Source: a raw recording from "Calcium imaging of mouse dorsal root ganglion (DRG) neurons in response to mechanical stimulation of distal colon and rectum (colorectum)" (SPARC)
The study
The authors keep the colorectum, spinal nerves and DRGs (T12 to S1) connected ex vivo in 32–34°C Krebs solution, stimulate the colorectum mechanically (distension, mucosal shear) and chemically, and image whole ganglia to find which sensory neurons respond and where they lie.

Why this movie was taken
It is one of many recordings across ganglia, mice and stimuli, not chosen for what it shows, so it may be uneventful. T12 DRG, female mouse 20200129, 15.5 weeks, saline group. VGLUT2 sensory neurons express GCaMP6f (brighter when calcium rises); widefield. The stimulus, inferred from the file name, is probably graded colorectal distension (15 to 60 mmHg); onset times are not recorded. Only a small share of a ganglion's neurons serve the colon. Top: fluorescence as deposited, reduced in size. Bottom: same field, aligned, showing rise over baseline relative to surroundings (black none, white 4%), lightly smoothed; it hides field-wide changes, and focus shifts, movement or drifting debris can light it up; rings or crescents are probably dust. 175 frames, about 0 to 35 s (timed from this mouse's other recordings), one in 12 of 2100 kept, so brief events can be missed. Scale not recorded.

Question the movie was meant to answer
Does calcium change in any neurons of this ganglion during the recording, and if so where and when?

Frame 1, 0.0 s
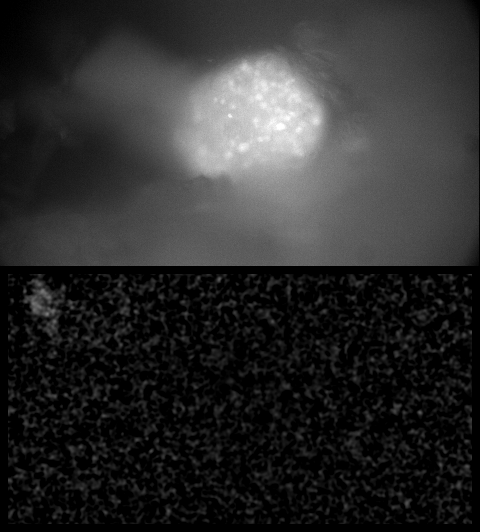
The ganglion packs the cell bodies of sensory neurons into one compact mass. Each soma sends one axon branch toward the periphery and another into the spinal cord. The pale, blurred band leaving one side is probably an attached nerve or root. In colonic afferents, stretch of the gut wall opens mechanically gated channels in the endings, and spikes travel along the spinal nerves to the ganglion. Spikes that invade the soma open voltage-gated calcium channels, and GCaMP6f in the VGLUT2 neurons brightens as it binds the entering calcium, usually decaying over a second or so. Distension, the probable stimulus, therefore tests which somata receive colonic input, and few at T12 should.

The neurons look at rest. Dozens of somata stand out at differing brightness, but that reflects indicator level, depth and resting calcium together, so a bright cell is not necessarily a firing one. Over the ganglion, the rise-over-baseline map shows only fine noise, with no soma-sized spot. The one diffuse glow lies well outside the ganglion, in dim surroundings without visible cell bodies, so it is probably drifting material or shifting out-of-focus light rather than neuronal calcium. Whether the colon is already being distended cannot be told from this frame.

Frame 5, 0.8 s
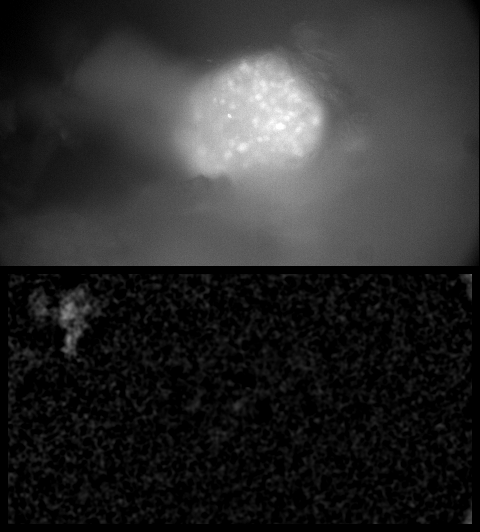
The sensory neurons remain essentially quiet, with no clear sign that colonic input is driving any soma. One candidate needs watching: a faint patch, roughly soma-sized, in the half of the ganglion away from its fibrous upper margin, has kept about the same place for the last half second. It barely exceeds the noise, so it could be a neuron beginning a small calcium rise or a slight focus change around an already bright cell. A spike burst would probably give a sharper rise confined to one soma.

The stronger glow outside the ganglion abruptly changes shape and spreads toward the blurred edge of the presumed nerve or root, leaving a weaker patch behind. Changing place and outline fits drifting material, or a small shift of that out-of-focus tissue, better than calcium in fixed cells. Calcium in conducting axons should instead follow the nerve's length, which this does not. This strengthens the earlier non-neuronal reading.

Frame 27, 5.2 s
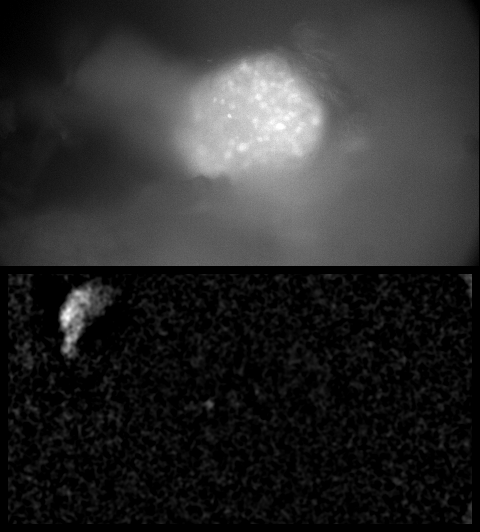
Three sensory neurons are changing their calcium by 5.2 s. One near the ganglion's centre brightens by about 2% between roughly 2.5 and 4 s and then stays level. A second, near the margin opposite the fibrous one, starts near 3.6 s and is up by more than 2% and still climbing at 5.2 s. Both are compact, and their neighbours stay flat, which favours calcium over movement. The rise map hides both, because its baseline sits above their early level and leaves them as dark pits until about 4 s. Rises over a second or more fit repeated spikes summing their calcium loads, although slow local defocus is possible.

A third soma, near the presumed nerve, lights up abruptly at 5.2 s, as expected if spikes have just invaded it. The earlier faint patch lasts to about 4 s and then fades; so small a fluctuation cannot be assigned to firing.

The outside glow fades by 2.2 s, then returns, stronger, along the nerve's blurred edge, flanked by darkening. Returning to the same edge favours back-and-forth tissue movement.

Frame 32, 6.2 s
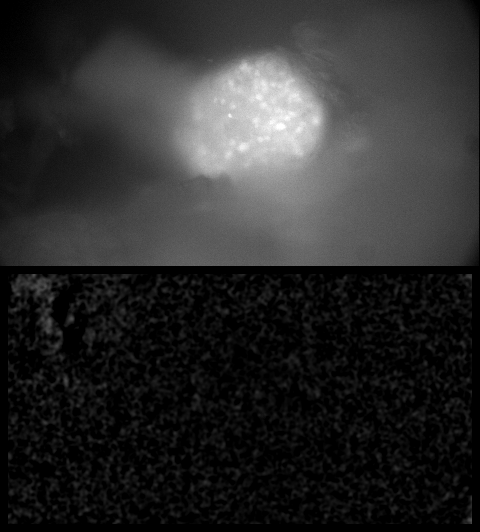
The sensory neuron near the presumed nerve has a small, brief calcium transient. It rises within a few tenths of a second, peaks at 5.2 to 5.4 s at about 2% and merges with the noise by about 6 s. Fading over about half a second fits GCaMP6f releasing calcium as pumps and exchangers clear it after one or a few spikes, rather than a sustained discharge. Whether colonic stretch drove it or it fired spontaneously cannot be told.

The neuron near the opposite margin behaves differently. Its fluorescence keeps climbing and is about 3% above its starting level by 6 s, while the central neuron holds its earlier 2% step. A climb lasting more than two seconds cannot be a single spike's calcium, so that cell is probably firing repeatedly. The rise map still barely shows either cell.

The glow along the nerve's edge holds nearly steady while the brief transient fades, so the two do not share a time course. It then weakens at 6.0 s and collapses by 6.2 s, leaving faint patches around a dark strip, as expected if the tissue shifted back abruptly.

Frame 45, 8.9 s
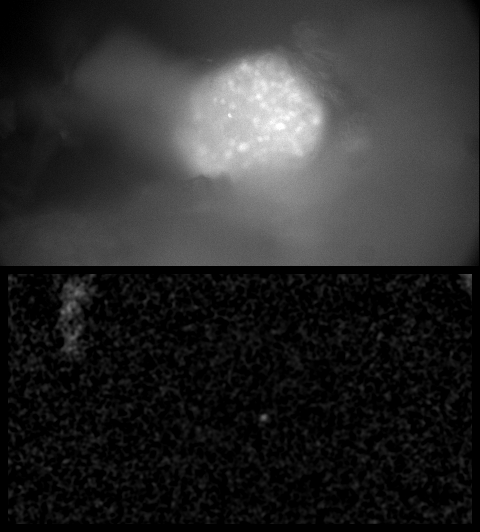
The sensory neuron near the margin opposite the fibrous one resumes building up calcium, making it the clearest response so far. Its fluorescence pauses at about 3% above its starting level from 6 to 7.5 s, then climbs to about 4.5% by 8.9 s. The rise map shows only this second stage, as a compact spot that emerges at 8.0 s and is distinctly stronger by 8.9 s. The whole climb has taken more than five seconds. A single spike should make GCaMP6f rise much faster, so repeated spikes probably admit calcium before the last load is cleared, with a slower spell in between. Colonic stretch could drive this, but so could spontaneous firing. The cell is clearly separate from the one that fired at 5.2 s, and the central neuron stays at its earlier raised level.

Meanwhile the glow by the nerve repeatedly strengthens and weakens, and at 8.9 s brightens where a dark strip had been. This supports back-and-forth tissue movement. The soma's climb does not follow it, making motion a less likely cause, though a slow local focus change remains possible.

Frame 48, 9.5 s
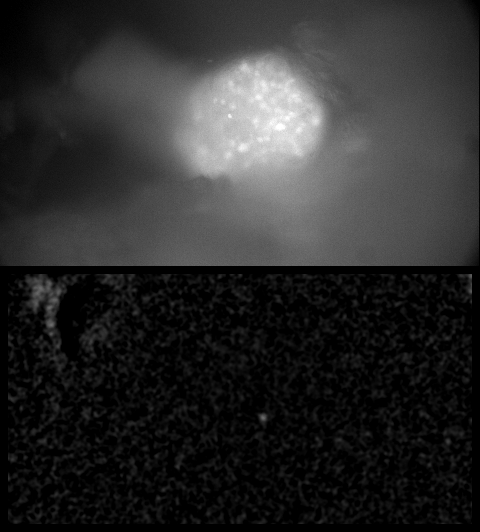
The candidate neuron is holding its calcium up. Its soma-sized spot stays in the same place at close to the same strength from 8.9 to 9.5 s, so the climb has levelled into a plateau. The 5.2 s spot, by contrast, was lost in the noise within about half a second. A single spike's calcium would probably be noticeably decaying by now, so continued firing is the likelier explanation, with each spike admitting about as much calcium as pumps and exchangers remove. That would suit a slowly adapting afferent under maintained stretch, but ongoing spontaneous firing would look the same. No other soma rises clearly, so there is no recruitment of neighbours.

The tissue by the presumed nerve gives a useful control. Its glow persists at 9.1 s, nearly vanishes by 9.3 s and has become a dark strip with brighter flanks by 9.5 s, probably another shift. The soma barely changes meanwhile, which further weakens movement as its cause, though slow local defocus is not excluded.

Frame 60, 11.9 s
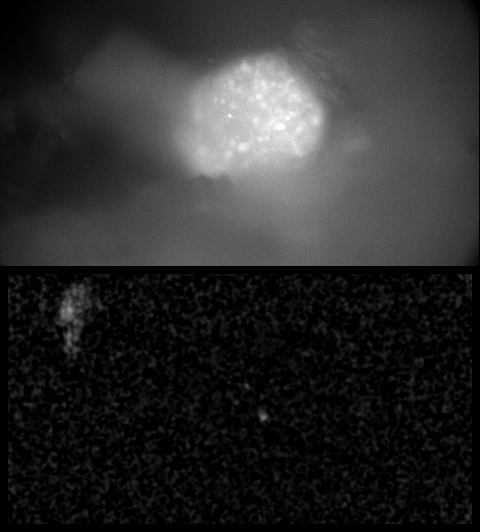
The neuron near the opposite margin keeps its calcium raised, now about 3 s after it levelled off. Its signal stays put throughout and looks slightly stronger at 11.9 s. GCaMP6f would probably have decayed markedly after a single burst, so repeated spiking remains the likeliest explanation, though slow local defocus could still mimic it.

A faint, compact spot also emerges nearer the ganglion's centre around 11 s and holds its place to 11.9 s, making chance noise less likely. It overlaps the central neuron whose fluorescence stepped up by 4 s and has stayed up, but is centred roughly half a soma's width from it. It may therefore be a neighbour that has just begun to fire, or a small extra rise in the same cell. Because the central neuron rose before the marginal one, this late spot should not be read as a higher threshold being reached.

The tissue by the presumed nerve passes from a dark strip to near baseline by 10.7 s, darkens again at 11.1 s, then brightens by 11.9 s. Neither soma follows these reversals, so that movement is unlikely to produce their signals.

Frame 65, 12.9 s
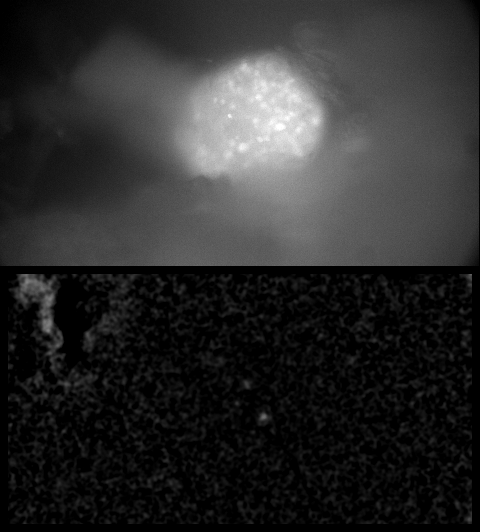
The neuron near the opposite margin keeps its calcium raised, bright at 12.9 s and now about 4 s after levelling off. The weaker spot beside the central neuron holds its place and is slightly clearer than at 11.9 s, an added rise of about 0.5 to 1% on top of that cell's earlier step. Continued spiking would sustain both, though slow local defocus is still possible and the stimulus remains unknown.

Another neuron may have fired briefly. A faint, blurred patch in the part of the ganglion toward the nerve appears at 12.1 s, persists through 12.5 s, and is fading at 12.7 s and lost by 12.9 s. This fits a small transient in a deeper soma whose light is scattered, but it barely exceeds the noise. A speck smaller than the responding somata, between them, has kept its place since about 11.3 s. It lies where a faint patch sat at the start, and such slow, small changes need not be firing.

The tissue along the nerve's edge brightens until 12.5 s, then reverses to a dark strip by 12.9 s. None of these cells reverses with it, so this movement is not driving them.

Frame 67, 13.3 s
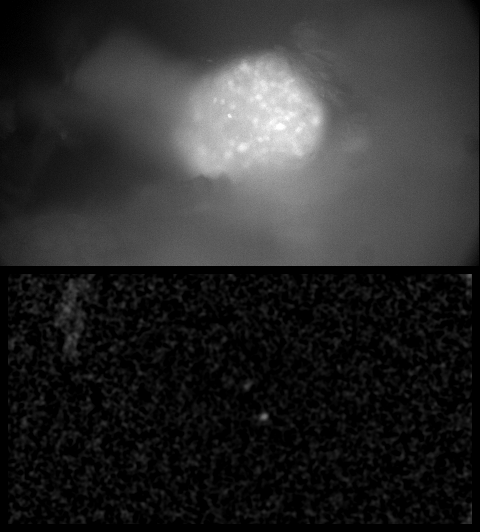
The neuron near the opposite margin keeps its calcium raised and is as bright at 13.3 s as at 12.9 s, having held its level for more than 4 s. The weaker spot beside the central neuron stays in place, just above the noise, and has lasted about 2 s. Neither decays as it would after a single burst, so repeated spiking that balances calcium clearance remains the likeliest cause. No further soma joins them. The possible transient toward the nerve does not reappear. The small speck drops out of view by 13.1 s; it had lasted too long for chance noise, but is too weak to call a neuron firing.

The tissue at the nerve's edge reverses again: the dark strip with bright flanks narrows at 13.1 s, and a faint bright strip takes its place by 13.3 s. Both somata hold steady through this, so that movement again fails to explain them, though slow local defocus is still not excluded.

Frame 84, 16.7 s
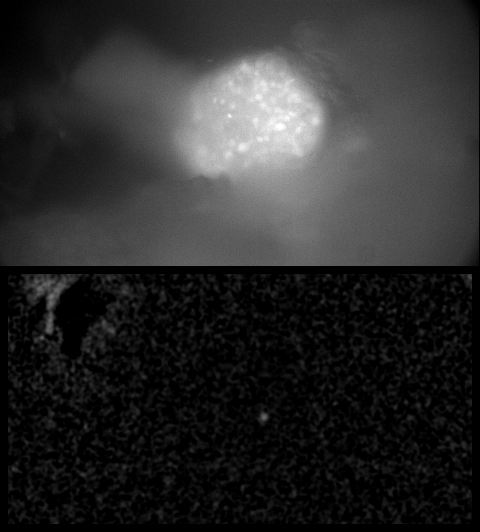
The neuron near the opposite margin still keeps its calcium raised almost 8 s after levelling off, while the added signal beside the central neuron dies away. That weaker spot is almost lost in the noise by 13.9 s and flickers only faintly before vanishing. In the cell's own fluorescence it subsides over about two to three seconds, as calcium would if spiking slowed and pumps and exchangers gained on what was left. The central neuron itself does not fall back to rest: it stays about 2% above its level at the start, so its early step persists and only the later increment has gone. A neighbouring soma ending a short bout would look like this.

The marginal neuron may be slightly dimmer at 16.7 s, but within its earlier flicker. Sustained repeated spiking remains the likeliest cause, although so flat a level also suits slow local defocus.

The tissue by the nerve hardly changes as the weaker spot fades, then shifts at 14.5 s, settles by 15.5 s and shifts strongly again at 16.7 s. The marginal neuron follows none of this.

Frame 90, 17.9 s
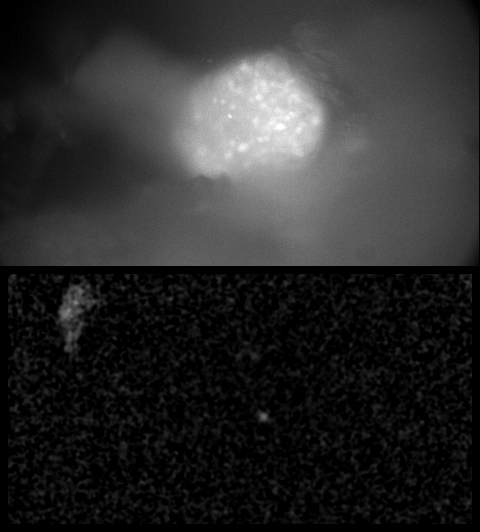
The neuron near the opposite margin still keeps its calcium raised, now about 9 s after levelling off, while no other neuron clearly changes. Its spot holds the same place and nearly the same strength from 16.7 to 17.9 s, so the slight dimming suspected at 16.7 s was not the start of a decay. Steady firing with calcium entry matched by clearance remains the likeliest cause, as in a slowly adapting afferent, but slow local defocus would also look this flat. The spot beside the central neuron does not return, and that neuron holds its earlier, small raised level. A very faint, diffuse patch toward the fibrous margin at 17.9 s could be a deeper soma starting to rise, but it is too close to the noise to count yet.

The tissue by the nerve makes a full swing: its dark strip and bright flanks are strongest near 17.1 s, collapse by 17.5 s, and a bright strip grows in their place by 17.9 s. The marginal neuron ignores this reversal too.

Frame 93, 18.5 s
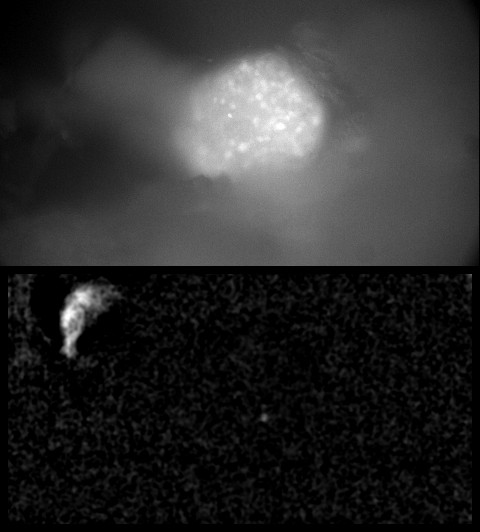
The neuron near the opposite margin still has raised calcium, but perhaps slightly less than before. Its spot stays in place and weakens a little from 17.9 to 18.5 s. Slower firing would do this, because pumps and exchangers would then remove calcium faster than spikes admit it, but the drop is still within the flicker seen earlier. No other soma changes. The faint patch toward the fibrous margin is lost by 18.1 s, so it was probably noise rather than a deeper neuron starting to rise.

The tissue along the presumed nerve's edge brightens steadily through the interval, becoming one of the strongest glows so far. The soma dims slightly meanwhile, so it does not share that rise, although a small focus change in the ganglion could lower its signal. The glow grows in place along a fixed edge, and on its outer side the raw fluorescence falls by nearly as much. Light moving from one side of an edge to the other is what a shifting, out-of-focus piece of tissue gives; calcium in axons would add light without taking it away beside them. The darkening on the ganglion's side is absent from the raw fluorescence, so it comes from the map's comparison with surroundings.

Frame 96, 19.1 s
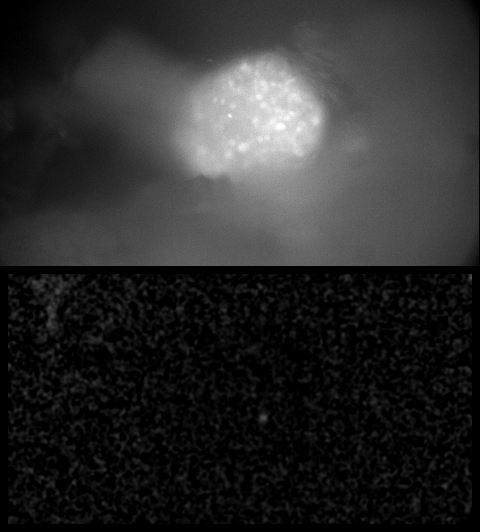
The neuron near the opposite margin keeps its calcium raised, now about 10 s after levelling off, and no other soma clearly joins it. Its spot stays in place but dims a little further from 18.5 to 19.1 s. Its own fluorescence slips only from about 4.8% above the starting level to about 4.4%. Slightly slower spiking would do this, but so small a drop could also come from scatter or a slight shift of the ganglion. Continued spiking that balances calcium clearance still fits best. The neuron lies near the ganglion's margin, where a sideways shift would probably light a strip along the edge rather than one compact soma. Slow local defocus remains possible.

The tissue by the presumed nerve swings back quickly: its glow holds until 18.7 s, has clearly weakened by 18.9 s, and is almost gone by 19.1 s, leaving a faint trace farther from the ganglion. The soma loses only a small part of its signal meanwhile, so this large, fast movement again fails to explain it.

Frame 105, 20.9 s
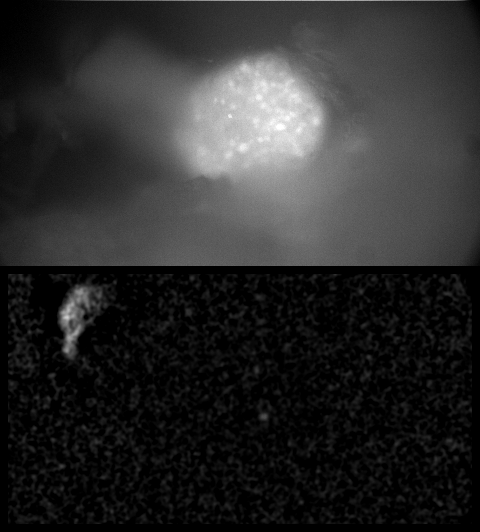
The neuron near the opposite margin still holds its calcium up, about 12 s after levelling off, and no other soma clearly changes. Its spot recovers from 19.3 to 19.9 s, then weakens by 20.5 to 20.9 s to its lowest strength since the plateau began. Its own fluorescence is still about 4.3% above the starting level, so most of the calcium rise remains. Spiking may be slowing a little, letting pumps and exchangers gain on entry, but one dip cannot establish that. A slowly adapting afferent under steady stretch or a spontaneously active neuron would look alike, and slow local defocus remains possible.

The tissue at the presumed nerve's edge darkens at 19.3 s, recovers by 20.3 s, then jumps between 20.5 and 20.9 s to one of its strongest glows. The glow fills much the same strip that had darkened, as expected if a dim edge is swinging back and forth rather than axons carrying calcium signals. The last two bright peaks lie over 2 s apart, so perfusion pulses could drive it, though earlier swings were irregular. The soma does not brighten with this abrupt jump.

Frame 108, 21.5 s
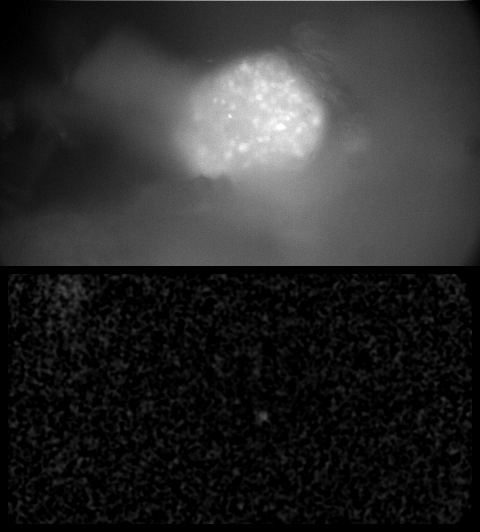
The neuron near the opposite margin still keeps its calcium raised, now more than 12 s after levelling off. Its soma-sized spot stays in place and is scarcely brighter at 21.5 s than at 20.9 s, so it has not regained its plateau. Its own fluorescence sits about 4.3% above the starting level, against almost 5% before. Continued spiking, perhaps a little slower, would hold calcium at such a level. I would not read much into small differences, because at 21.5 s faint, broken texture also appears across the ganglion toward its fibrous margin. That texture is too diffuse for single somata and suggests the ganglion itself moved or defocused slightly, which could also nudge this cell's signal. A faint speck nearer the centre barely exceeds the noise, so it does not establish another responder.

The tissue by the presumed nerve swings back: its glow holds until 21.1 s, weakens by 21.3 s and is nearly gone by 21.5 s, leaving a diffuse trace. The soma's signal outlasts this collapse too.

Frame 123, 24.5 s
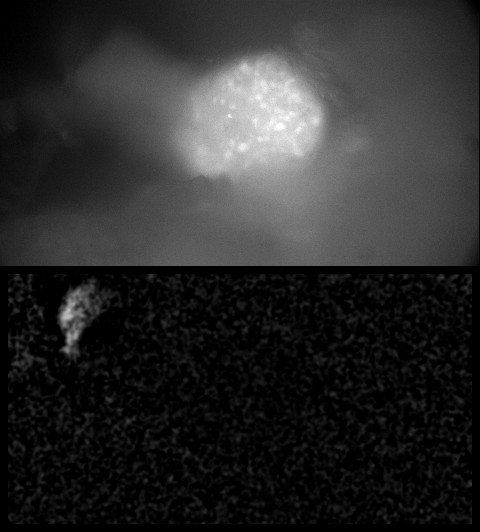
The neuron near the opposite margin is losing calcium slowly, and has not returned to rest. Its fluorescence slides from about 4.3% above the starting level at 21.5 s to about 3.5% by 24 s, so roughly two thirds of its peak rise remains. On the rise map the spot weakens from 22.1 s and is lost by about 23 s, but that map's high baseline hides what is left. A fall this gradual is much slower than GCaMP6f's own decay after a spike. It suggests that spiking is slowing rather than stopping abruptly, or that calcium held in the cell's stores and mitochondria is being cleared slowly. In published recordings of this preparation each distension step lasts 5 s (PMC6513768). If that holds here, a plateau of over 10 s is too long to mark one step. Slow defocus is less likely, since the neighbouring somata do not dim with it.

The central neuron stays near its earlier raised level. The tissue by the presumed nerve changes little from 22.1 to 22.9 s while the soma dims, then swings to a very strong glow at 24.5 s without reviving the spot, so this movement does not explain the loss.

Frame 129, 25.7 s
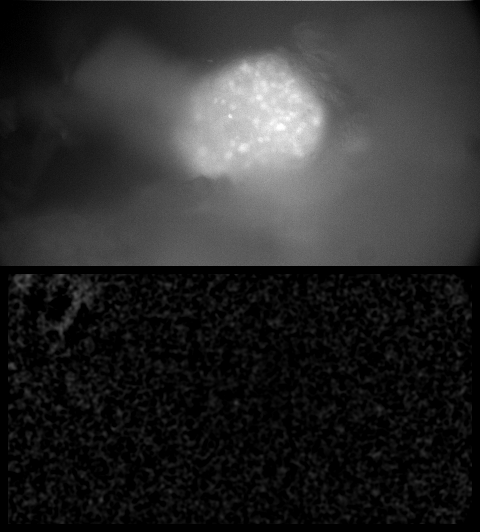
One sensory neuron near the presumed nerve probably fires a brief burst. A compact, soma-sized spot is absent at 24.7 s, clear at 24.9 to 25.3 s, weak at 25.5 s and lost by 25.7 s. A rise over a few tenths of a second and a fall about as quick fit one or a few spikes admitting calcium, which pumps and exchangers then clear from GCaMP6f. Within the accuracy of alignment the soma is the one that fired at 5.2 s, with the same size and shape of transient, which makes both events more credible. In another recording of this layer, made with mucosal shear, a soma at the same place gives similar transients every few seconds. Its firing is therefore not specific to distension, and may be spontaneous.

The neuron near the opposite margin keeps losing calcium slowly but is still about 3% above its starting level.

The tissue by the nerve glows strongly before the spot appears and still glows as it fades, collapsing only by 25.7 s. Its modest peak overlaps the spot, so a small movement contribution cannot be excluded.

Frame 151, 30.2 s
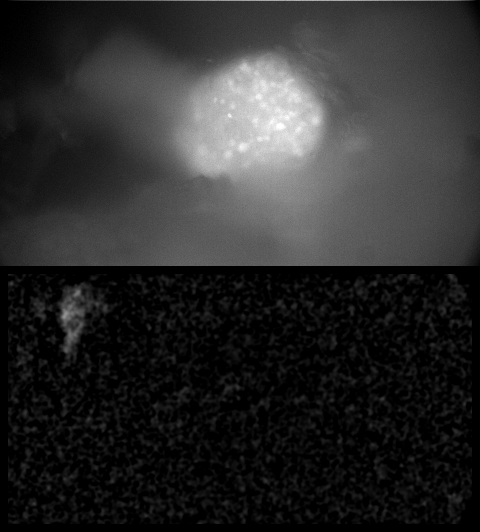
The neuron near the opposite margin reaches its lowest calcium since its climb, but not full rest. Its fluorescence falls from about 3% above the starting level to about 2% near 29 s, then begins to turn up by 30.2 s. From plateau to low point the fall has taken some 9 s, which suits spiking that dwindles or slow clearance of stored calcium rather than one abrupt stop. No spot is visible on the rise map, whose baseline hides this level. The central neuron holds its small early step. The cell near the presumed nerve does not clearly fire again, though a transient as short as its last one could be missed between sampled frames. A faint speck at the ganglion's nerve-side margin around 27 s is part of a ring, probably from dust on the optics, and not a soma. Fading distension or waning spontaneous firing would both fit.

The tissue by the nerve still moves: a dark strip opens by 27.2 s, is widest at 28.0 s, closes by 28.8 s and gives way to a strong glow by 30.2 s. No soma-sized spot accompanies this full swing, so that movement does not readily imitate a responding neuron.

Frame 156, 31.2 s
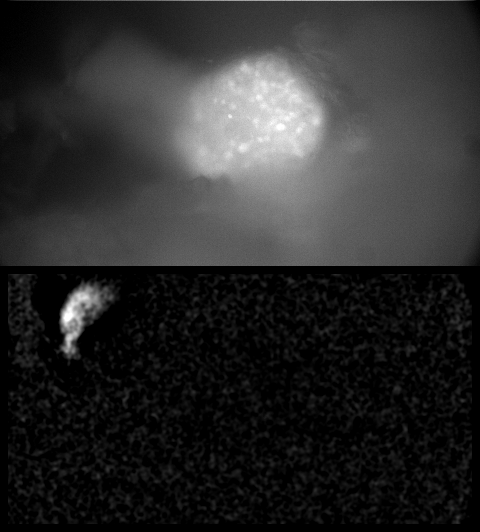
The neuron near the opposite margin is probably starting to fire faster again. Its fluorescence, lowest near 29 s, climbs from about 2.5% above its starting level at 30.2 s to about 3.3% by 31.2 s. Neighbouring somata do not brighten with it. The rise map does not yet show the change, because its baseline sits above this level. A renewed climb over a second or more again fits repeated spikes adding calcium faster than it is cleared, from a fresh stimulus or a new spontaneous bout. The cell near the presumed nerve shows no new burst, and the central neuron stays level. A few faint, broken arcs inside the ganglion on its nerve side at 30.2 to 30.6 s are gone by 30.8 s. They trace fixed rings, so they are probably dust shadows revealed by a slight shift, not cells.

The tissue at the presumed nerve's edge is nearly steady until 30.6 s, then brightens abruptly by 30.8 s and reaches one of its strongest glows by 31.2 s. It grows along the same fixed edge and does not travel down the nerve, so a renewed tissue shift remains likeliest. The soma's climb overlaps this shift but begins before it.

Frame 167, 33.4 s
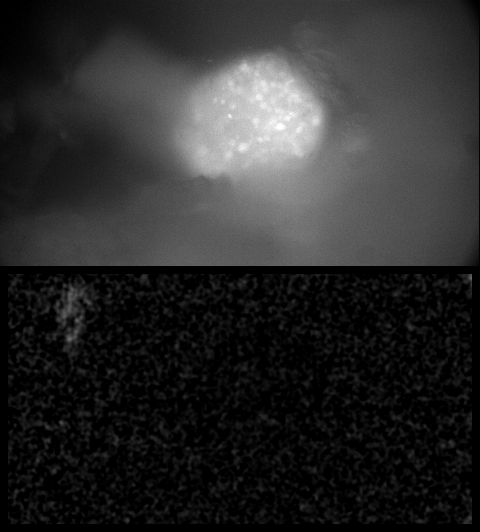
The neuron near the opposite margin is active again. A soma-sized spot at exactly its position emerges faintly at 31.6 s, is clear by 32.0 s, holds to 32.8 s and weakens to the edge of the noise by 33.2 to 33.4 s. The cell's own fluorescence shows this as the top of a second climb, reaching almost 4% above its starting level by 32 s and dipping only slightly by 33.4 s. The calcium has therefore not cleared; the spot fades because the rise is only just above the map's baseline. A climb lasting two to three seconds fits repeated spiking, as in the first bout, rather than a brief burst. The cell could be answering a new stretch or cycling spontaneously. No other soma clearly joins it.

The tissue by the presumed nerve dips slightly at 31.6 s, glows strongly again from 32.0 s and collapses between 33.0 and 33.4 s. The soma's rise overlaps this glow, but its fluorescence stays high when the glow collapses, which argues against a shared movement.

